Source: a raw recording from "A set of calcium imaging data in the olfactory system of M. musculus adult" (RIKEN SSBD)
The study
In vivo two-photon GCaMP imaging (Olympus FV1000) of the adult mouse olfactory system, covering sensory neuron cell bodies, their axon terminals in glomeruli, and mitral/tufted cell dendrites and cell bodies. The collection compares activity during nasal airflow and during odors at several dilutions.

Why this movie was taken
It is one of repeated trials (field anterior2, trial 4) at airflow rate 100, probably mL/min; the same field was also recorded at 50 and 200. It shows olfactory bulb mitral/tufted cell dendrites in glomeruli. The GCaMP variant and genotype are not recorded. Left: fluorescence in gray, fixed contrast, lightly smoothed. Right: dF/F of the same field against the 0-9 s mean, 4 um blur: black no change, red +30%, yellow +80%, white +150% or more, blue -25%, cyan -50%. Field 509 x 509 um, 1.99 um per pixel. 104 frames, 0.429 s apart, 3-frame running mean, 0.0 to 44.2 s of a 45 s recording. Airflow times are not recorded; onset near 13 s is only an estimate from sampled trials of the series, and the end is unknown. No motion or bleaching correction, so movement can mimic signal, especially at sharp edges. Sniffs cannot be resolved; fast flicker or banding may be aliasing.

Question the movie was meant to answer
Does dendritic calcium signal change during nasal airflow without a named odor, and if so where, when and in which direction?

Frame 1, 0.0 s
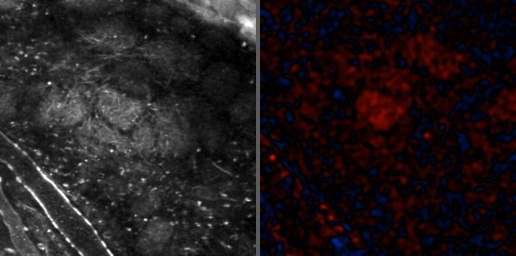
The mitral and tufted cells send apical dendrites up into the glomeruli of the olfactory bulb, where each dendrite ends in a tuft. In the mouse bulb generally, each glomerulus gathers sensory axons carrying one receptor type. These axons release glutamate onto the tufts, while periglomerular and short-axon cells restrain both the axon terminals and the dendrites. GCaMP reports the calcium that enters the tufts through glutamate receptors and voltage-gated channels. Here the tufts form rounded, fibrous territories roughly 50-110 µm across, with dendrites running between them and a blood vessel about 45 µm wide crossing one corner.

The experiment asks whether airflow alone moves this calcium. It could do so because some sensory neurons respond to mechanical force as well as to odorants, because air carries trace odors, or because breathing changes.

The bulb is probably still before airflow, but it is not uniformly quiet. One central glomerulus sits about 10% above its own early mean across its whole tuft, and a group farther toward the bright tissue edge is weakly raised, while the equally well-labelled neighbour barely differs. Such glomerulus-shaped selectivity suggests recent or ongoing input, perhaps breathing-driven, more than uniform bleaching. Paired rises and falls along the vessel wall are probably slight movement.

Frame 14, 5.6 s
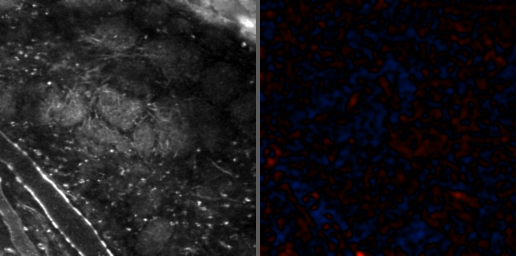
The tufts of the central glomerulus lose the extra calcium they held at the start and settle near their resting level. The raised signal falls from about 10% to 5% by 0.9 s and is gone by about 1.7 s, and the weaker group toward the bright tissue edge fades with it. A fall this fast fits tufts pumping out calcium, and GCaMP releasing it, after a burst of excitation that began before recording. What triggered the burst is unseen; a brief bout of stronger sniffing is one guess. Light-induced fading when scanning began is unlikely, because it would not easily single out one glomerulus and other trials of this field start without a comparable rise there.

The elevation was therefore transient rather than steady input. The same glomerulus then dips about 5% below its mean near 4 s and largely recovers by 5.6 s. Because the early elevation raises that mean, the dip is not good evidence of inhibition. Before the estimated airflow onset, the baseline therefore already drifts by glomerulus, and any later response must exceed that.

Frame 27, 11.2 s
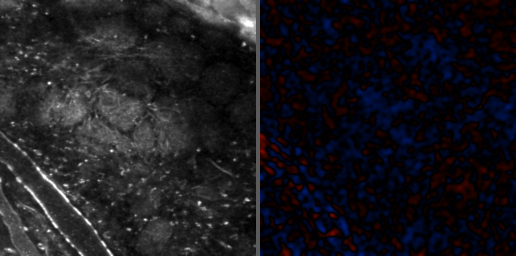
The mitral and tufted tufts stay near rest, with no sustained calcium response before the estimated airflow onset. Small rises and dips, probably around 10% or less, come and go within about a second. A faint rise on the side of the central cluster away from the vessel at 6.4 s has largely gone by 7.3 s, when weak patches lie nearer the bright tissue edge. A shallow dip spans several glomeruli at 10.3 s and is patchier by 11.2 s.

These patches cross glomerular borders, unlike the opening transient, which filled one glomerulus. That argues against a strong input through one receptor type. Weak breathing-coupled excitation, sampled at different phases as the scan crosses the field, could produce them, as could slight focus shifts or noise. The late dip is too small and brief to show inhibition, particularly against a mean raised by the early transient. Paired changes along the vessel wall still suggest tissue movement.

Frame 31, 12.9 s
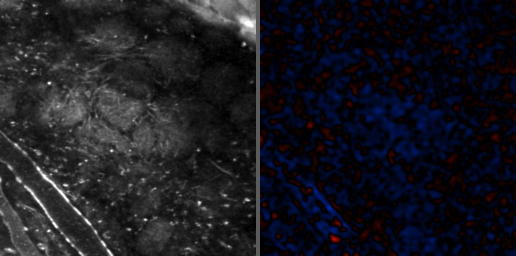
The mitral and tufted tufts still show no excitation as the estimated airflow onset approaches; no glomerulus fills with calcium signal. Instead, the shallow dip persists over the central cluster, becoming more continuous from about 12.0 s and still present at 12.9 s, mostly around 10% or less. My earlier description of this dip as brief now needs correcting, since it has lasted in some form for about 2.5 s.

The dip spreads across neighbouring glomeruli and their borders, so it probably reflects a shared cause more than the loss of one receptor's input. Weaker tonic sensory drive or broader inhibition by periglomerular and short-axon cells could lower calcium this way. Slow bleaching, a slight focus change and the mean inflated by the opening transient are at least as likely. A weak raised patch in the neuropil below the cluster fades by 12.4 s, and the vessel wall still gives paired changes that suggest movement.

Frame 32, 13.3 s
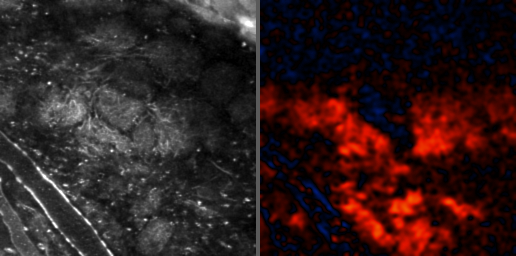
The mitral and tufted tufts now take up calcium abruptly in many glomeruli, matching the estimated airflow onset. The rise, roughly 20-35%, fills most of the central cluster, the glomeruli farther below it and strands of neuropil beside the vessel. The tufts also brighten in raw fluorescence while the vessel walls hold position, so movement cannot explain it. Sensory axons probably release glutamate together, driven by mechanical force, trace odor or a changed breath.

One well-labelled glomerulus in the middle of the cluster, with the smaller one beside it, stays at or slightly below rest between excited neighbours. Its sensory input may be weak or later, or short-axon and periglomerular cells may hold it down; the earlier dip prevents calling this new inhibition.

The quiet glomeruli nearer the bright tissue edge prove little yet: the flat boundary suggests the scan passed them before onset. Frame averaging also probably understates the first rise.

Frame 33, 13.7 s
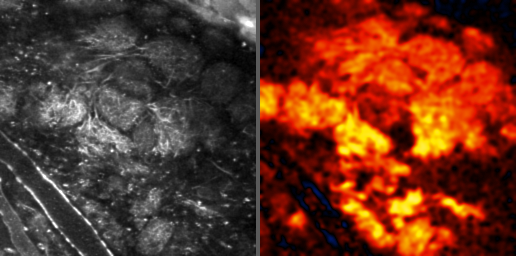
The mitral and tufted tufts are now excited across almost the whole field, including the glomeruli toward the bright tissue edge, which rise about 30-50%. Their arrival one frame late supports the idea that the scan passed them before onset, so it shows no travelling wave. The earlier responders climb to roughly 60-90%; frame averaging alone could make a sudden step look like this, so the strength difference between the two groups is not yet reliable.

The signal follows glomerular outlines, with darker gaps between them, as expected if many receptor channels drive their own tufts together. Mechanical force, trace odor or a changed breath all remain possible.

The large glomerulus I described as staying at rest now rises weakly and patchily, so its input is weak or delayed rather than absent. The small round one beside it stays near rest between strongly excited neighbours on the same scan lines. It probably receives little drive, or local inhibition cancels it, but no clear drop in calcium shows suppression.

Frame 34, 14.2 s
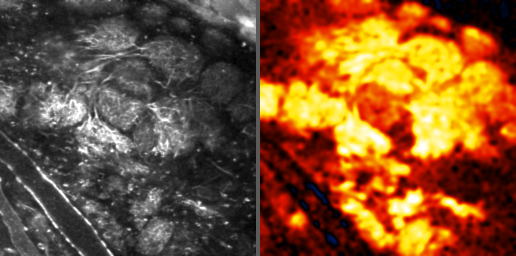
The mitral and tufted tufts keep gaining calcium. The glomeruli toward the bright tissue edge roughly double their rise to about 80-100%, while the brightest earlier responders reach about 150%. Part of this climb is the three-frame average catching up with an abrupt onset, so it does not by itself show growing sensory drive. The late group closing the gap further weakens any case for a real strength difference between the two.

Dendrite bundles entering the cluster also rise strongly, so calcium increases outside the tufts too. Action potentials spreading along the apical dendrites would probably do this, though nearby neuropil may contribute.

The large central glomerulus now rises almost throughout, by about 30-40%, confirming a weak response. The small one beside it is no longer quite at rest, reaching perhaps 10-20%, some of which could be light from its bright neighbours. Both look weakly driven or locally restrained; neither shows calcium falling below rest.

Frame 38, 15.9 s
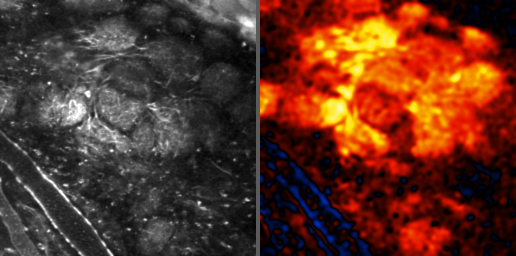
The mitral and tufted tufts reach peak calcium around 14.6 s, a frame earlier in the isolated glomerulus, then lose much of it by 15.9 s, so excitation is a brief burst rather than a plateau. Many strong responders fall from roughly 100-140% to 35-65%, and the neuropil strands beside the vessel fall to about 20% or less. Sensory drive has probably weakened, whether because airflow or a strong breath ended, receptors adapted, or periglomerular and short-axon cells cut glutamate release; calcium clearance and GCaMP unbinding then set the decay.

Decay differs between glomeruli. The fibrous one farthest from the vessel stays near 80%, while a large round one on the same scan lines drops to about 35%, so scan timing cannot explain it. Longer input or slower calcium clearance could.

Of the two weak central glomeruli, the large one peaks near 55% with its neighbours, while the small one rises late, to about 40% at 15.0 s, before falling to 18%. Its lag behind neighbours on the same lines points to weak or delayed input rather than stray light from them.

A compact body beside the entering dendrites is still near its peak, about 110%, at 15.9 s, over a second after the tufts; it may be a tufted or juxtaglomerular cell. The vessel begins to widen, by about 1 µm.

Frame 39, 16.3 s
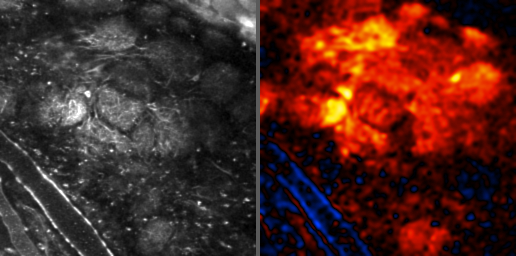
The mitral and tufted tufts continue to lose calcium, so strong drive has probably not resumed. The glomeruli on the side away from the vessel fall from roughly 55% to 30% within one frame, close to rest at their far margin. The fibrous glomerulus still holds about 60%, which supports longer input or slower clearance there.

The large, weakly driven central glomerulus barely changes, near 25-30%, while its stronger neighbours fall toward its level. Its drive may be weaker but longer lasting.

Two compact bodies outlast the surrounding tufts: one beside the entering dendrites stays near 110%, and one at the edge of a round glomerulus eases to about 80-85%. They are probably juxtaglomerular cell bodies, perhaps external tufted cells; a soma has less membrane per volume than thin dendrites, so it clears calcium more slowly.

The vessel keeps widening, by almost 2 µm, as its walls shift outward on both sides. Opposite wall movement fits dilation more than tissue drift, so the dips inside it are not evidence of inhibition. The delay of a few seconds behind the burst suggests a blood-flow response to the neurons' activity.

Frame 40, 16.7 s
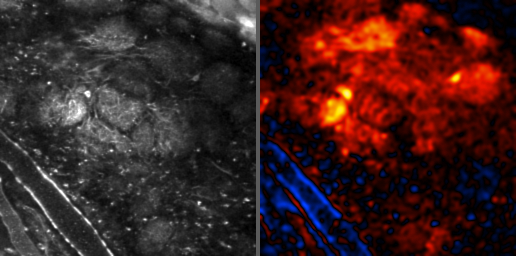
The mitral and tufted tufts keep clearing calcium with no sign of renewed drive, and the differences between glomeruli widen. Tufts on the side away from the vessel fall by half, to about 15%, and the isolated glomerulus far below the cluster nears rest. The fibrous glomerulus continues its slower decline, to about 45%, so its prolonged response is fading rather than sustained.

The two compact bodies also begin to lose calcium, to about 95% beside the dendrites and 70% at the round glomerulus, while tufts around them dim further; a late, slow fall strengthens the case for slow clearance in cell bodies. The brightest part of the glomerulus beside the entering dendrites holds near 65% while the rest of it falls to about 15%; a cell body or a separate, longer-driven tuft may lie there.

The large central glomerulus keeps just under 20%, but in stripes, so slight tissue displacement may contribute and my suggestion of longer-lasting drive is less secure. Its small neighbour is almost at rest, without clear suppression.

The vessel is now about 2.7 µm, or 6%, wider than before the burst, so its dilation grows while neuronal calcium falls.

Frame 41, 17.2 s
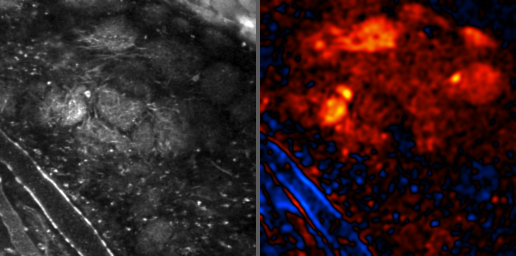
The mitral and tufted tufts keep returning toward rest, leaving a few places with persistent calcium. The large central glomerulus falls from just under 20% to 10% and its stripes fade, so its weak response is ending too, and longer-lasting drive there looks less likely still.

The bright part of the glomerulus beside the entering dendrites dims to about 55%. I suggested a cell body there, but this patch is roughly 45 µm across with several bright points, too large for one soma; it is more likely a small glomerulus or a tuft compartment with longer input or slower clearance. The neighbouring compact body has dropped to about 75%, and the fibrous glomerulus to about 40%.

The small central glomerulus now slips just below rest, by perhaps 2%. Local inhibition outlasting its weak excitation could do this, but the dip is no larger than its pre-onset one, and tissue shift or bleaching remains possible.

The vessel is about 3.5 µm wider than at rest. In rats, stimulating the olfactory nerve raises bulb blood flow within about 1-3 s (PMC10717392), so this dilation is probably driven by the burst.

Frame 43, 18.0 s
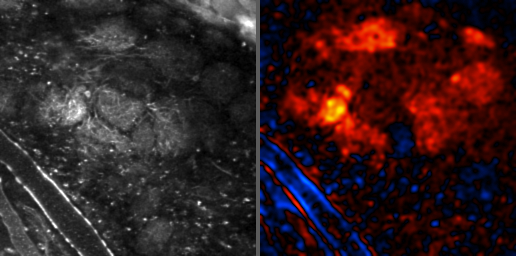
Some mitral and tufted tufts are being excited again, weakly, while others keep clearing calcium. The patch beside the entering dendrites climbs back from about 50% to 60% by 18.0 s. The glomerulus below it and those on the far side of the small central one recover to about 20%. Slow clearance cannot raise calcium, so this patch probably receives renewed input, perhaps from another breath or continuing airflow. The fibrous glomerulus meanwhile drifts down to about 30%, so the new drive is selective, unless breathing reaches its scan lines at another phase.

Both compact bodies dim, the one beside the dendrites to about 50%, which favours slow clearance over continued firing if they are somata.

The small central glomerulus falls further, to about 5% below rest, and the dip now fills its outline while its neighbours rise. That contrast makes local inhibition by periglomerular or short-axon cells more plausible and uniform bleaching less so. Lost tonic input or tissue shift could still explain it. The large central glomerulus is almost back at rest.

The vessel reaches a plateau nearly 4 µm, about 9%, wider than at rest, so its response peaks some 3 s after tuft calcium did.

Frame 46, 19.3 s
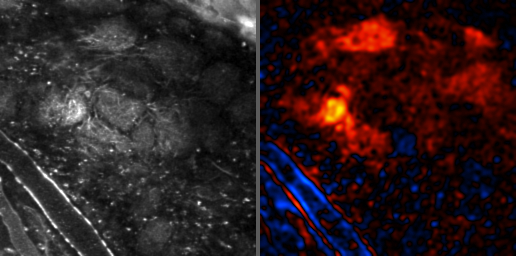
The mitral and tufted tufts end their weak second excitation at different times. The glomeruli on the far side of the small central one fall from about 20% to under 10%, and the round one farther out drifts to about 16%. On scan lines close to the far-side tufts, the patch beside the entering dendrites keeps climbing to about 70% at 18.9 s before slipping to just over 60%. The fibrous glomerulus bottoms near 26% and starts to rise. Clearance alone should keep lowering calcium, so continuing sensory input, probably from airflow or breathing, now explains this persistence better than the slow clearance I offered earlier.

The compact body at the round glomerulus's edge fades into its surroundings by 18.9 s, in keeping with a soma clearing calcium after its tuft.

The small central glomerulus stays about 5% below rest even as its far-side neighbour quiets. Inhibition driven moment by moment by that neighbour is therefore less likely; inhibition from still-active glomeruli, lost tonic input or tissue shift remains possible.

The vessel holds its dilation of nearly 4 µm while calcium stays raised in only some tufts, as expected if blood flow follows activity with a lag.

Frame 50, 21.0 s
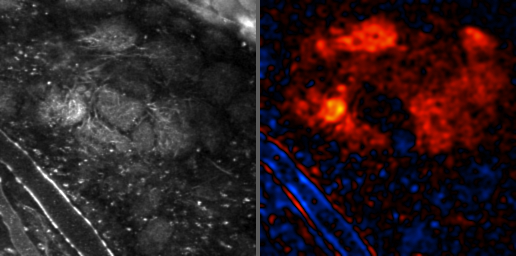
The mitral and tufted tufts on the far side of the small central glomerulus receive another weak excitation. Their calcium lies near 8% until 19.7 s, begins rising by 20.2-20.6 s and reaches about 20% by 21.0 s. This repeats the recovery these tufts showed near 18.0 s, so input waxes and wanes with a period near 3 s.

The patch beside the entering dendrites dips to about 40% and recovers to 50%, roughly with the far-side tufts. The fibrous glomerulus does the opposite, rising to about 35% at 19.7 s and slipping to 30% by 21.0 s. It lies on scan lines sampled about a tenth of a second earlier, and a dim area on similarly early lines also falls as the far-side tufts rise. The slow rhythm is therefore probably an alias of faster, breath-like input sampled once per frame, though truly alternating drive remains possible.

The small central glomerulus stays about 5% below rest and does not deepen as its neighbour rises, again arguing against inhibition tied moment by moment to that neighbour. The large central one slips to rest or just below in patches, too weakly and unevenly to show inhibition.

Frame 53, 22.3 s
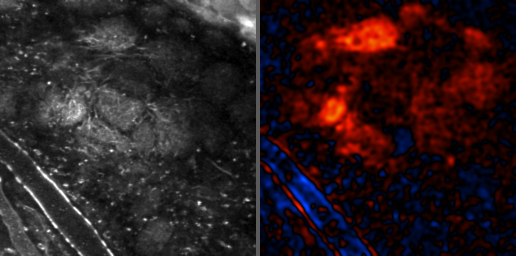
The mitral and tufted tufts on the far side of the small central glomerulus lose their latest weak excitation. Their calcium holds near 20% until 21.5 s, then falls to about 9% by 22.3 s, completing a second rise and fall since the main burst. The patch beside the entering dendrites also drops, to about 40%, so its drive is not steady.

Tufts on earlier scan lines gain calcium instead. The fibrous glomerulus edges up from about 29% to 32%, and a dim area beyond it emerges near 14%. Such opposite swings could mean input reweighted among receptor channels, but line-by-line sampling of a shared breathing rhythm would look the same and is at least as likely. The glomerulus below the patch rises slightly as far-side tufts on neighbouring lines fall, so sampling may not explain everything.

The small central glomerulus stays about 5% below rest despite its neighbour's decline, again not tracking it. The large one dips at 21.9 s and recovers by the next frame, too briefly to show inhibition.

The vessel has started to narrow, to just under 3 µm above its resting width, as tuft activity weakens.

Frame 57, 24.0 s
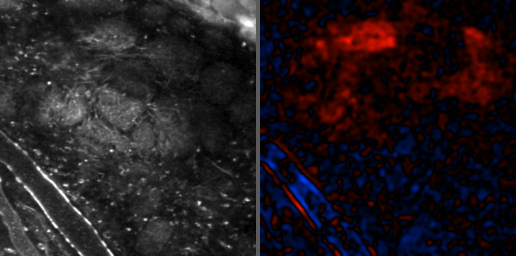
The mitral and tufted tufts that had held their calcium now lose it, so the input sustaining them is probably ending. The glomerulus below the patch beside the entering dendrites falls first, from about 16% to 9% by 22.7 s. The patch itself declines steadily from about 40% to 10%. The fibrous glomerulus climbs to about 38% through 23.2 s, then drops to about 20% by 24.0 s. This quick fall shows that it can clear calcium fast, further weakening my early suggestion of slow clearance and supporting continued drive during its plateau. Airflow may have stopped, about 10 s after the estimated onset, but a breathing pause or another lull would look alike.

The round glomeruli farthest from the vessel keep about 10-15%, so the loss is not uniform.

The small central glomerulus stays about 4-5% below rest, but by 24.0 s its outline blurs as neighbouring tissue dips too. Part of its dip may therefore be a shared baseline shift, which weakens the case for local inhibition.

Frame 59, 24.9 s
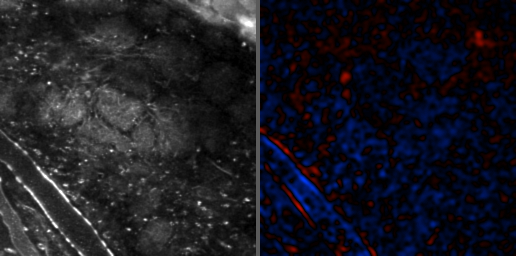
The remaining excited mitral and tufted tufts now lose their calcium together, so a shared drive has probably ended. The fibrous glomerulus falls from about 20% to 6% by 24.5 s and is close to rest by 24.9 s, while the patch beside the entering dendrites reaches rest or just below. The glomeruli farthest from the vessel follow, apart from one small spot near 15%, so their earlier hold was only a delay. Different receptor channels emptying within about a second favours an end of airflow, although a breathing pause would look similar.

Two compact bodies near the entering dendrites, about 35 µm apart, behave differently. The one that stayed bright after the burst loses its last calcium, from about 13% to 7%, which fits slow somatic clearance ending with the drive. The other, farther from the vessel, climbs from about 9% to 14% while every tuft around it falls, so it is probably beginning to fire as the drive stops.

A dip of about 3-6% now spreads across most of the cluster, and the small central glomerulus no longer stands out. Local inhibition there looks still less secure. Lost tonic input, broad inhibition or bleaching could produce this shared undershoot.

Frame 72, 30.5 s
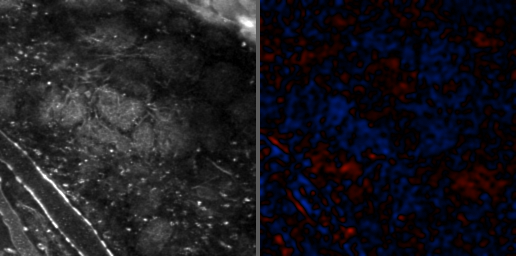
The mitral and tufted tufts stay near or slightly below rest, so the drive behind the burst has not returned. That strengthens the case that airflow ended near 24-25 s, though continuing flow with adapted receptors remains possible.

The second compact body beside the entering dendrites keeps gaining calcium, to about 25-30% at 25.7-26.6 s, before fading by 29.6 s. It rises only after the tufts empty, and in other trials of this field the same body also rises after the tufts quiet. That is an OFF response, probably rebound firing or release from inhibition when sensory drive stops; a few juxtaglomerular cells respond this way to odor offset (PMC3578271). At about 16 µm it is the right size for a soma.

Two patches rise weakly by 28.8 s, to about 5-10%, and persist: one in neuropil between the cluster and the vessel, one far across the field among fine processes. Delayed dendritic activity could do this, though tissue settling back as the vessel narrows could contribute. The vessel has returned from about 2 µm above rest to 0.6 µm by 29.6 s.

A shallow dip of about 7-8% concentrates around 28.8-30 s in the patch that had stayed excited longest. Post-burst hyperpolarization, adapted tonic input or local bleaching could cause it; it is too weak to establish inhibition.

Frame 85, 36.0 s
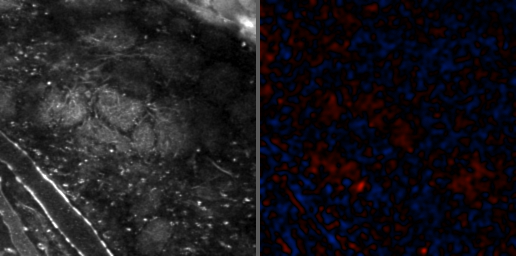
The mitral and tufted tufts stay near rest overall, but two central glomeruli gain calcium on their own. By 35.2-35.6 s the small central one fills to about 10-12%, with a weaker, patchier rise near 4% in the large one beside it; both are fading by 36.0 s. The small one's rise follows its outline, so brief spontaneous or breathing-driven sensory input fits better than a focus shift. The tufts that answered the burst weakly can therefore still take up calcium, although so small a rise says little about how far.

The broad dip across the cluster has mostly lifted by 31.3 s, so bleaching alone cannot explain it. The dip in the vessel-side glomerulus persists weakly, near 5% in its long-excited patch at 33.5 s, and is gone by 36.0 s, too small and variable to show inhibition.

The neuropil patch near the vessel peaks near 10-12% at about 33 s, then eases to 6%, while the far patch fades and returns. The vessel is already back at its resting width, so its recoil no longer explains the near patch; slow, delayed dendritic activity is more likely. A compact spot beside it reaches about 20% by 36.0 s, possibly a juxtaglomerular soma or dendrite firing.

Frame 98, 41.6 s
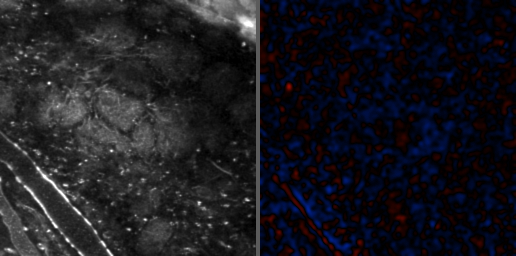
The mitral and tufted tufts stay near rest, and no glomerulus answers as it did during the burst, so the drive behind that response still has not returned. The weak rise in the two central glomeruli ends: the small one's filled outline is gone by 36.9 s and only faint, broken traces come and go afterwards, as expected of a brief input.

The neuropil patch near the vessel shrinks from 36.9 s and is lost by about 39.9 s, while the far patch fades more slowly and is gone by 41.6 s. The vessel walls stay within about half a micrometre of their resting places over this period, and both patches appear at similar late times in other trials of this field. They are therefore more likely a slow, delayed response of dendrites or other processes than a focus drift, though their cells are unidentified.

The compact spot beside the neuropil patch disappears within 0.9 s. That is faster than the earlier compact bodies cleared, so a thin dendrite or slight displacement now seems likelier than the soma I suggested.

A patchy dip of about 2-4% returns to the cluster, too weak to separate inhibition from slow bleaching.

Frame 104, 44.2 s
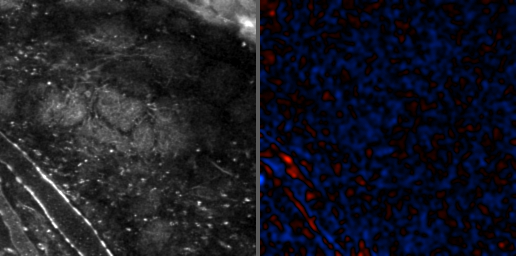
The mitral and tufted tufts end the recording at or slightly below rest, with no new excitation. The small central glomerulus's faint trace breaks up by 42.5 s, and a dip of about 3-5% spreads across the cluster and beyond. The isolated glomerulus below it also dips, by about 6%, from 42.5 s. The fine structure of that glomerulus and of the dendrites near the fibrous one is as sharp as at the start, and the vessel walls have shifted by less than a micrometre, so a large focus change is unlikely. Slow bleaching or a small fall in tonic activity explains this broad, shallow dip better than inhibition of particular glomeruli.

In this trial, then, dendritic calcium rose abruptly in most glomeruli near the estimated airflow onset, peaked within about 1.5 s, continued unevenly to about 24-25 s and never returned at that strength. The direction is clearly upward; suppression remains unproven. Mechanical force, trace odor and changed breathing cannot be separated here; repeated trials and the other airflow rates would test how closely the response follows flow.

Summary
Mitral and tufted cells receive sensory-axon glutamate on dendritic tufts in glomeruli, where local interneurons can restrain both partners; GCaMP reports the resulting dendritic calcium. At 0.0 s the large central glomerulus was about 10% above its early mean, then settled by about 1.7 s. Small drifts followed until 13.3 s, when calcium rose abruptly. By 13.7 s most glomeruli were excited, and at the peak near 14.6 s strong responders gained about 100-140%. Two central glomeruli rose less, to about 55% and 40%, the smaller one also late.

The burst then decayed unevenly. By 17.2 s tufts near the vessel were close to rest, while the fibrous glomerulus and the patch beside the entering dendrites stayed raised. Some tufts waxed and waned until 22.3 s, with a rhythm that is probably aliased. The remaining signal faded by about 24.9 s. Meanwhile the blood vessel widened by almost 4 µm (9%), most of it between 16 and 18 s, and narrowed again by about 30 s. Apart from weak late rises nothing comparable returned by 44.2 s, and the final shallow dips probably reflect bleaching or lower tonic activity.

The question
The movie answers this partly. Dendritic calcium clearly changes, and upward. It rises across most glomeruli and entering dendrites at 13.3-13.7 s, peaks near 14.6 s, becomes restricted to fewer glomeruli by 17.2 and 24.0 s, and is gone at 44.2 s. The bright tufts and steady vessel walls at 13.7 s rule out movement as the main cause.

The link to airflow is stronger when other trials of this field are compared. All five examined, at rates 50, 100 and 200, begin at the same time. At rates 100 and 200 the tufts empty together near 24-25 s; at 50, in one trial, they were near rest by 18 s. The flow times themselves remain unrecorded and breathing unresolved. In other work about half of glomeruli receive airflow-responsive sensory axons, with strength varying by receptor (PMC13116878), but mechanical force, trace odor and altered breathing cannot be separated here. Suppression is suggested, not proven: the small central glomerulus dipped only about 5% from 17.6 s to 25 s, and a dip recurs in the other trials, but lost tonic input would look the same.

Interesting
1. The large central glomerulus was the most active at 0.0 s yet among the weakest at 13.7 s, and it rose faintly again near 35 s with its small neighbour. Both are weak in every trial examined, so their receptor channels may respond poorly to this stimulus, or inhibition may limit them. Imaging their sensory axons alongside the tufts, with and without local GABA blockers, would separate these.

2. Glomeruli differed in persistence: the fibrous one held about 26-38% until 23.2 s, while many fell within seconds. Sustained versus adapting input is likely, because it later fell quickly. Its plateau was almost absent in one trial at rate 50 and near 65-80% in one at 200, so sustained drive may follow flow more than the first burst does. More trials with respiration recorded and faster scanning would test this.

3. The vessel's walls moved apart after the burst, so its darkening was part of a dilation rather than movement alone. It recurred in every trial, by about 2 µm at rate 50 and 6 µm at 200, and probably reflects neurovascular coupling; olfactory-nerve stimulation raises bulb blood flow in rats (PMC10717392). A plasma dye would measure diameter and flow directly.

4. One compact body beside the entering dendrites gained calcium only after the tufts emptied, at 25.7-26.6 s, and did so after the tufts quieted in the other trials. It is probably a juxtaglomerular cell with an OFF response (PMC3578271); varying flow duration while recording it would test that.

